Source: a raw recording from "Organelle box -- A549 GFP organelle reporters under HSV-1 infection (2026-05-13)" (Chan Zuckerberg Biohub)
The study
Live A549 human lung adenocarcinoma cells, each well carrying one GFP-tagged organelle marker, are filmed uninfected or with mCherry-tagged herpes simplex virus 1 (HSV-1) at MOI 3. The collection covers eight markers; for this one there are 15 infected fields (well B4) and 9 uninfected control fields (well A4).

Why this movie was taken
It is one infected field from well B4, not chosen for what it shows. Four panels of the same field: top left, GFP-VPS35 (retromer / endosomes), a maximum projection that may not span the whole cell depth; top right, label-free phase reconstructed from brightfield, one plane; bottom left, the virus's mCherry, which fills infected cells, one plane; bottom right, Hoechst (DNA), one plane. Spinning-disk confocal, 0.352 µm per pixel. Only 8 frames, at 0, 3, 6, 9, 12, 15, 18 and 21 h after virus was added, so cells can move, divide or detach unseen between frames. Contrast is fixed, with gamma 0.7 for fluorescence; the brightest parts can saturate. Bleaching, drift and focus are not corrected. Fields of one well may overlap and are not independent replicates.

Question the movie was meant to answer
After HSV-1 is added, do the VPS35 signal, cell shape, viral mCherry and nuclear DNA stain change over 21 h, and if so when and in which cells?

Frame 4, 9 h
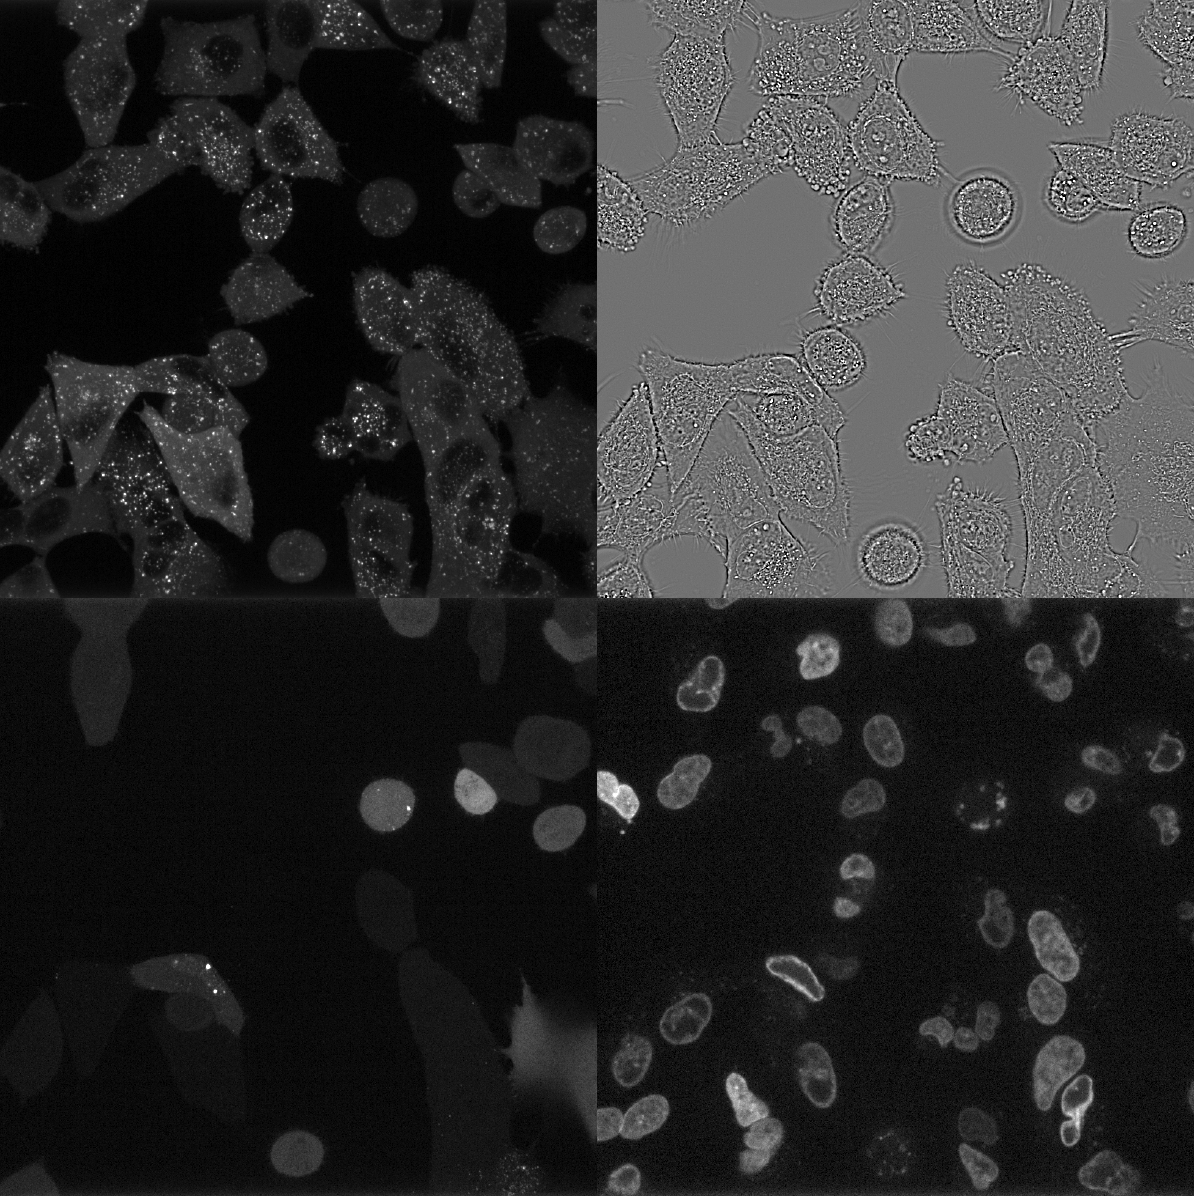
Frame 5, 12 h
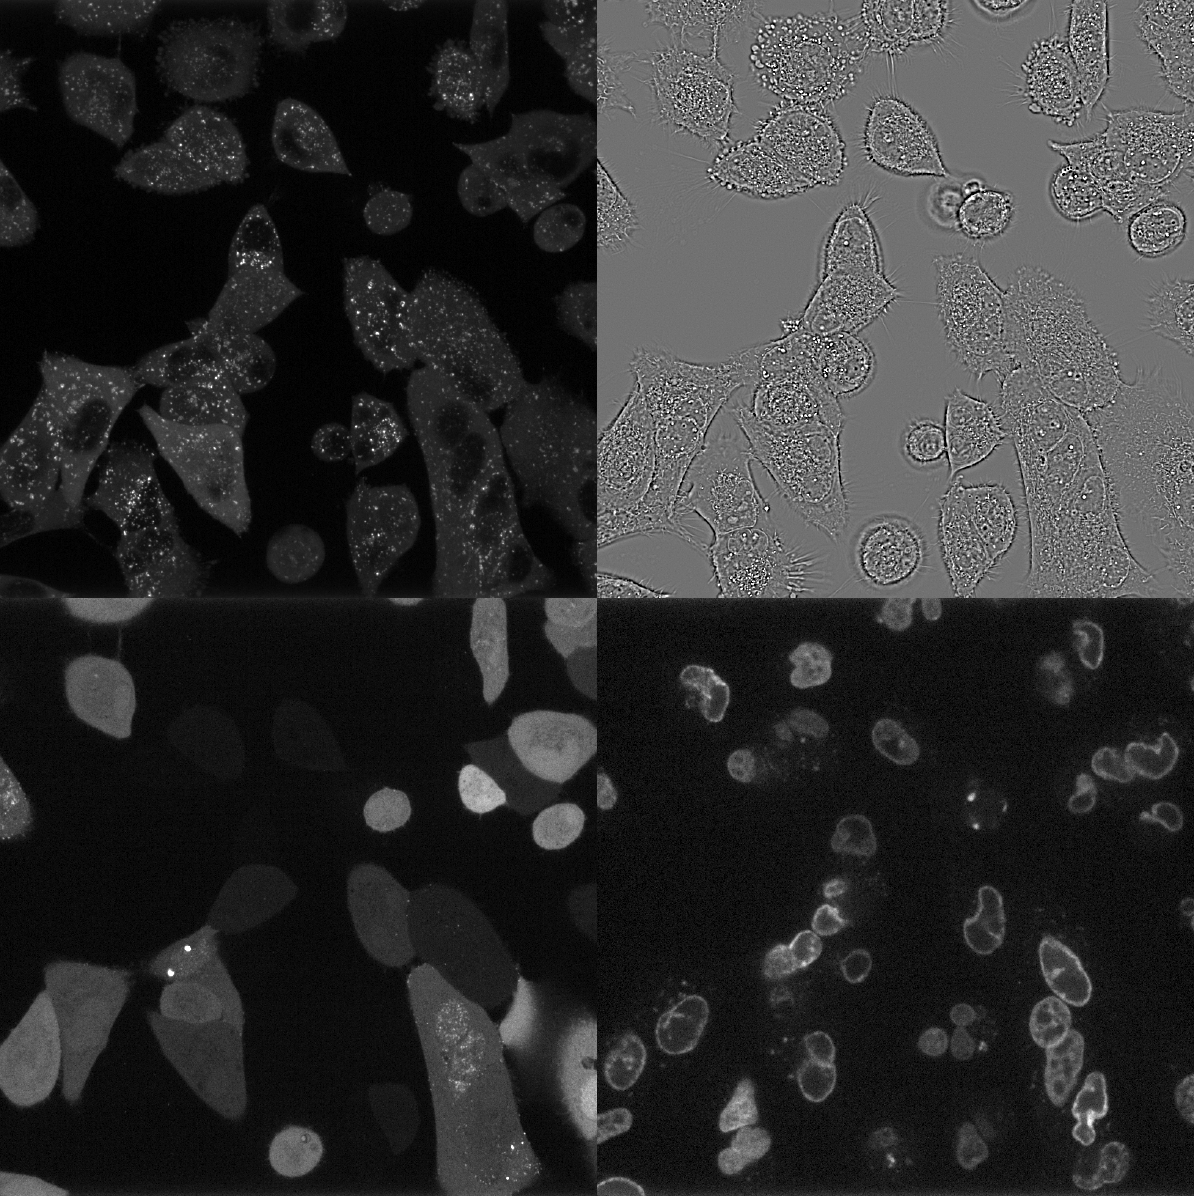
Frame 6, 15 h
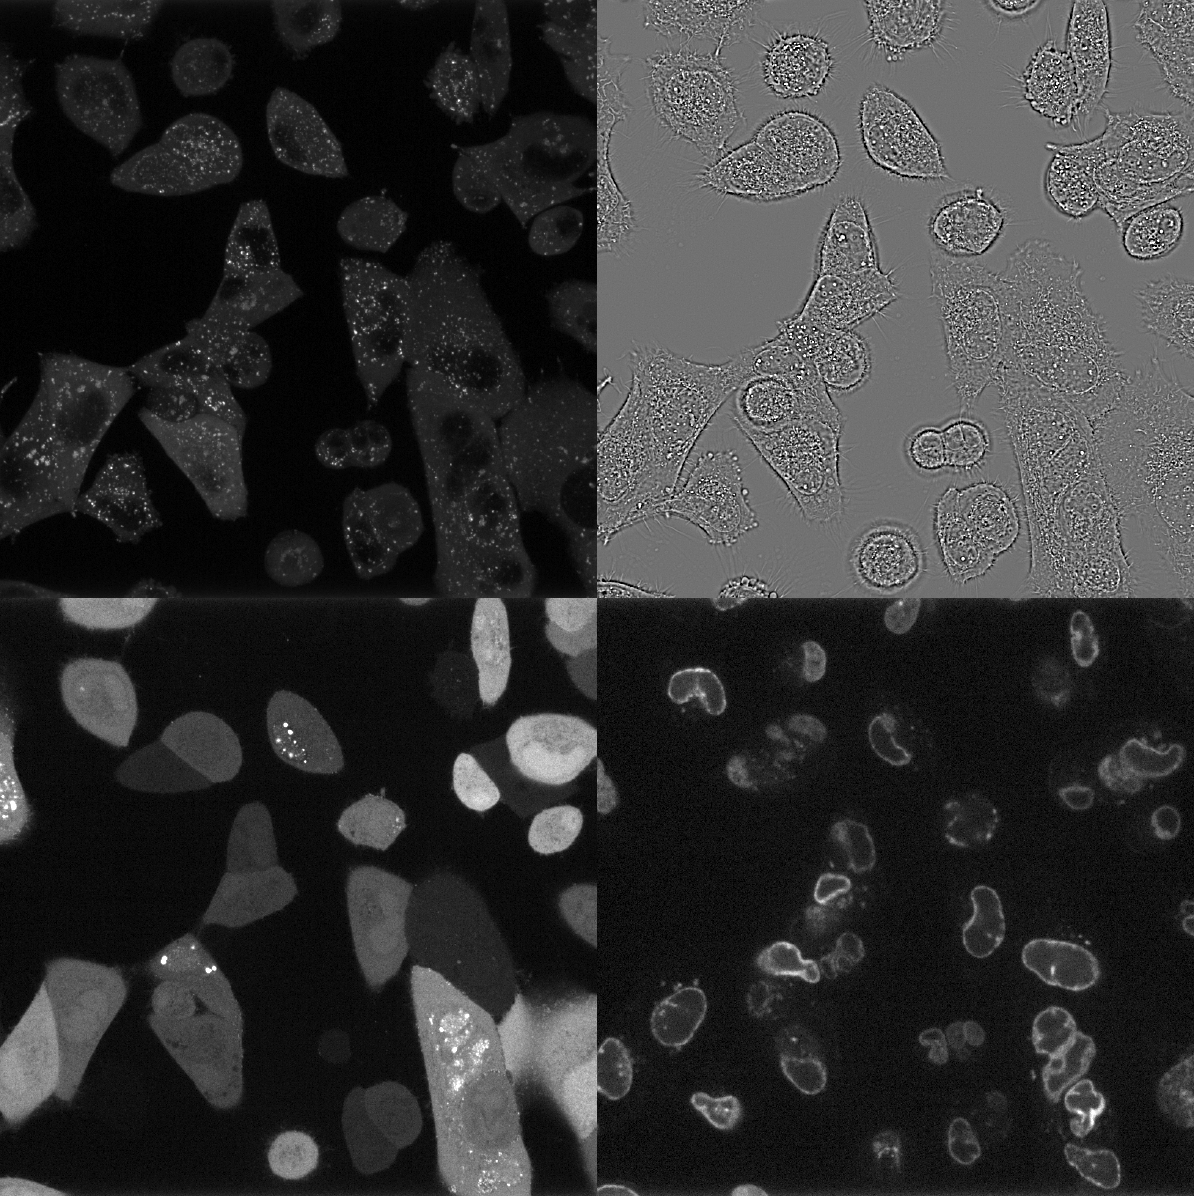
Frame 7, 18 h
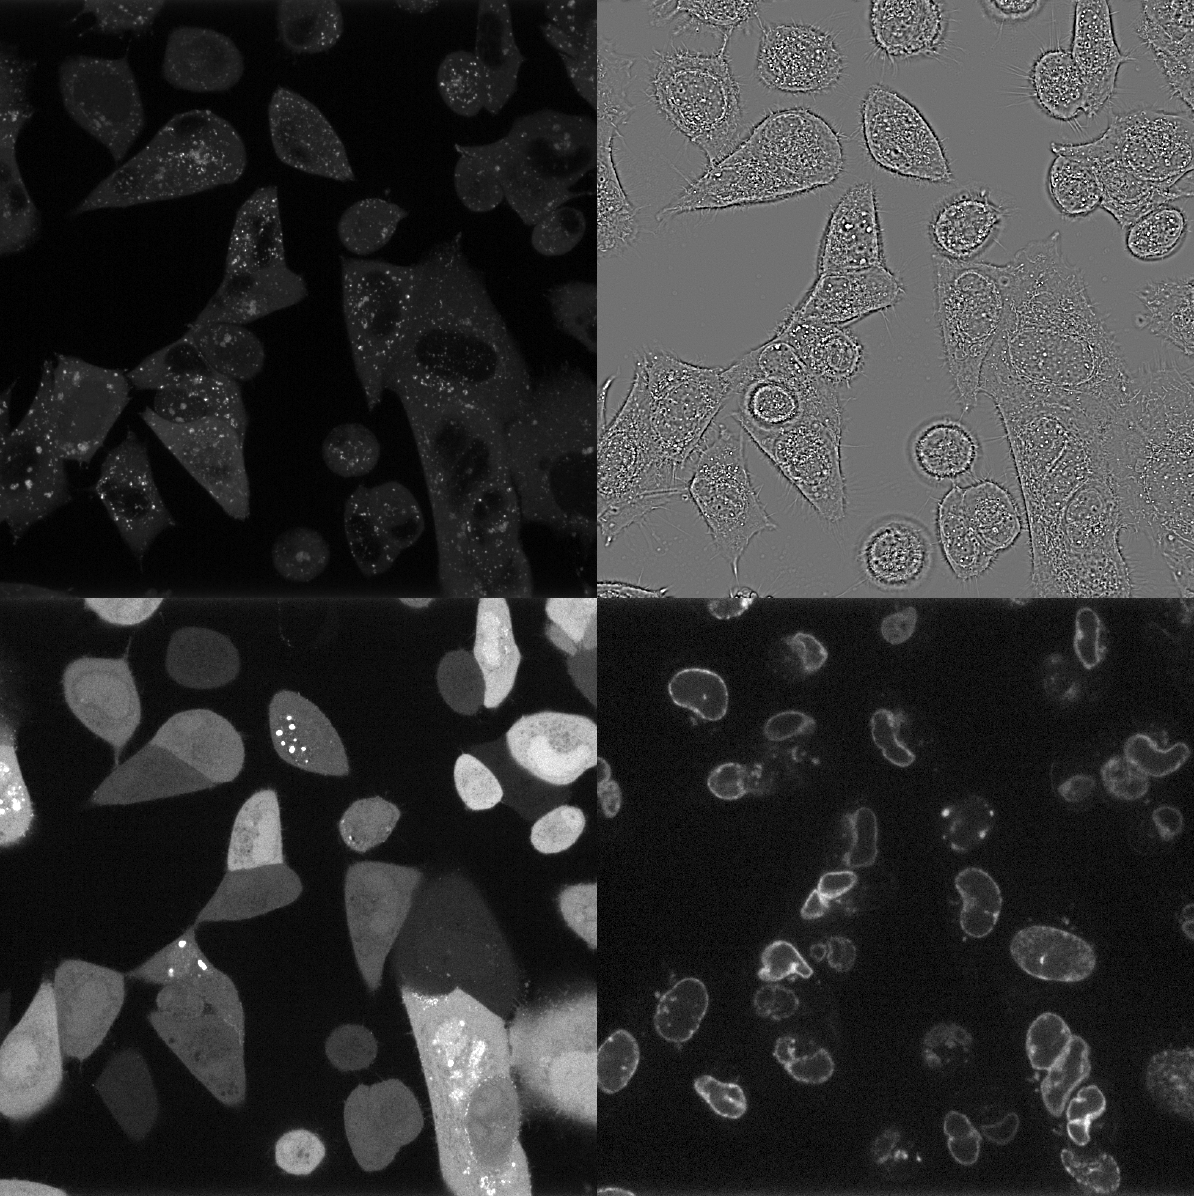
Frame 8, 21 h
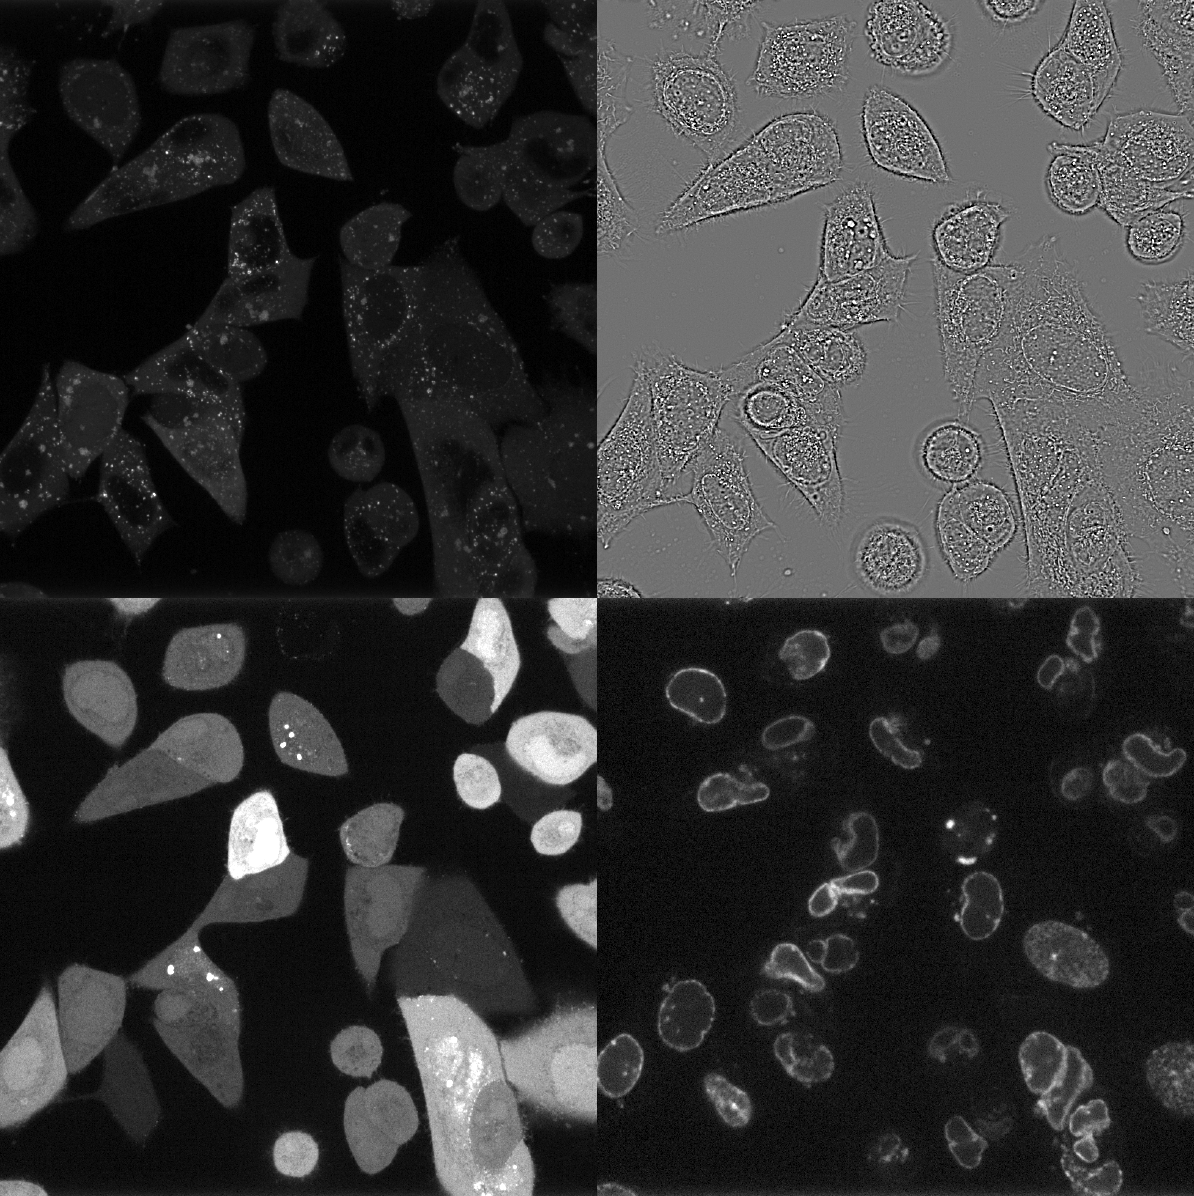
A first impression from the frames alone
Nuclei that excluded GFP-VPS35 fill with diffuse signal within one 3 h interval. Seen and measured in the notes: the nuclear-to-cytoplasmic ratio rises from about 0.4 to about 0.75 across infected fields and stays near 0.35 in two uninfected fields. Single nuclei switch within one interval while brighter mCherry neighbours stay dark. Known: pore dilation is reported in other HSV-1 infections. Inference: the nuclear barrier may fail abruptly, late, and independently of reporter level; cleavage of GFP from VPS35 or import could do the same. In the big cell the switch coincides with loss of the Hoechst rim, so barrier and chromatin layout may change together. Cytoplasm overlying the nucleus in the projection could mimic it.

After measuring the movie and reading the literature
Some infected nuclei suddenly fill with fluorescent signal
In six cells from three herpes-infected fields, a nucleus that had kept out a fluorescently tagged endosome protein filled with its signal within one 3-hour interval, while the cell kept its viral red protein; whether the nuclear barrier opened or the tag was cut loose is untested.

What could not be tested comes first. Only a maximum projection of GFP is available, with no barrier reporter, envelope marker or blot. The switch is seen; its cause is inferred.

Uninfected A549 cells keep GFP-VPS35 out of the nucleus (median ratio about 0.32). In six cells from three of four infected fields, a nucleus dark in one frame is filled in the next. In the main movie the lower-left cell goes from 0.42 to 0.89 at 15-18 h, the big cell from 0.35 to 0.77 at 18-21 h, and a border nucleus from 0.32 to 0.79 at 18-21 h. Two cells in B4_12 and one in B4_4 do the same. The upper-left nucleus ends filled, but without a measured abrupt rise. Most infected nuclei do not show it: 7 of 67 are cleanly filled at 21 h.

The projection can fake the effect. Sixteen uninfected nucleus-frames have high ratios, with many endosome puncta over them; none with few puncta exceeds 0.36. The switched nuclei are smooth and carry few puncta. Clean filling is found in 18 of 600 infected nucleus-frames, including repeats and some false calls, and 0 of 310 uninfected. Strict automated switches are 5 of 285 against 0 of 165, which alone is weak, and each condition is one well.

In five tracked switchers the nucleus gains 1.62-1.89-fold while the cytoplasm falls to 0.76-0.81, against a usual 0.91. Mixing predicts this and bleaching does not. Two measurements temper it: the upper-left cytoplasm falls as much with almost no nuclear gain, and final ratios range from about 0.73 to 1.14 rather than settling at one value. The viral mCherry is retained in all six, so the cells have not burst.

The best inference, about 65%, is that the envelope opened to protein of about 120 kDa or more. A burst of cleavage freeing GFP, overlying cytoplasm without puncta, or altered transport remain possible. Independence from reporter level is not demonstrated. Loss of the Hoechst rim is not required: four of six keep it, and the edge nucleus was speckled for two frames while dark. Both rimless nuclei did fill later, so a link is not excluded.

The record has no paper. The nearest paper opened, PMC6584977, shows dilated pores and envelope impairment in fixed HSV-1-infected cells. PMC7140721 reports from earlier work that gating stays intact late, which speaks against this reading or limits it to a minority. What is left as new is the live, single-cell timing, in six cells of one well. The archive's 3D stacks can test it directly.

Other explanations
1. Cytoplasm above the nucleus in the maximum projection (about 10% for the six cells). It clearly produces many high ratios: 16 uninfected nucleus-frames exceed 0.7, with median 13-15 puncta per 1000 px over them, and one uninfected pair jumps 0.41 to 0.78 with 10 puncta. No uninfected nucleus with few puncta exceeds 0.36. The switchers have 0.7-4 puncta per 1000 px and a smooth fill (five measured). A puncta-free cytoplasmic cap is not strictly excluded without single planes.

2. Cleavage releasing free GFP, which crosses intact pores (about 13%). Fits a diffuse fill. Against: puncta persist, and slow cleavage predicts gradual filling; a burst within 3 h is not excluded.

3. Altered transport: import, or lost export of soluble VPS35 (about 8%). The 1.14 in one cell would fit. Against: most end states are at or below 1.

4. Mitosis or death as an unrelated cause (about 3%). Against: nuclear outline persists, mCherry retained, cells attached. One filled nucleus rounds and shrinks afterwards (3694 to 3278 px), so a pre-death event is possible.

5. Bleaching, gain, focus (about 1%). Against: nucleus rises while cytoplasm falls, and dark neighbours in the same frame do not change.

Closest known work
Nearest: PMC6584977 (passages and discussion opened). HSV-1 in fixed Vero cells by cryo-SEM and TEM: dilated pores and holes at 12-16 h, rare membrane disruption, Us3-dependent; cites HSV-1 envelope breakdown. Same: late envelope impairment with wild-type HSV-1. Left as new: live timing in single cells, and a large cytoplasmic marker's signal appearing in the nucleus within 3 h.

PMC13185605 (passages opened): MHV-68, TEM, late nuclear integrity loss also with parental virus. Differs: gammaherpesvirus, fixed, days.

PMC7140721 (passages opened): states that no significant impairment of pore barrier and gating was found even late, citing work I could not open. This speaks against the barrier reading, or limits it to a minority of cells.

PMC8673650 and PMC5378911 (passages opened): permeability of marginated chromatin, not of the envelope to cytoplasmic protein.

PMC8066283 (opening of abstract only): VPS35 and HSV spread, no nuclear change mentioned there.

PMC4962089 (opening of abstract only): live shuttling reporter for nuclear ruptures in lamin-deficient cells; same kind of readout, no virus.

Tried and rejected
- Population N/C as proof of barrier loss: confounded by rounding and overlying cytoplasm.
- All automated N/C jumps as switches: 18 of 285 infected pairs and 1 of 165 uninfected; 12 of the 18 infected were discarded (puncta over the nucleus, or unconverted texture), and one of the 6 left (a small B4_5 nucleus, mCherry 500) is not counted as clear.
- Strict filter as complete: it missed B4_12 right (CV 0.37) and could not include the border nucleus.
- Rim loss as the cause or simultaneous partner: not required (4 of 6 keep the rim).
- mCherry as barrier probe: uninformative.
- Swelling at the switch: inconsistent (2967 to 3032, 3669 to 3694, 2565 to 2464, 4266 to 4577 px); filled nuclei not significantly larger (p=0.49).
- Upper-left cell as a clean abrupt example: downgraded.
- Independence from reporter level: downgraded to not demonstrated.

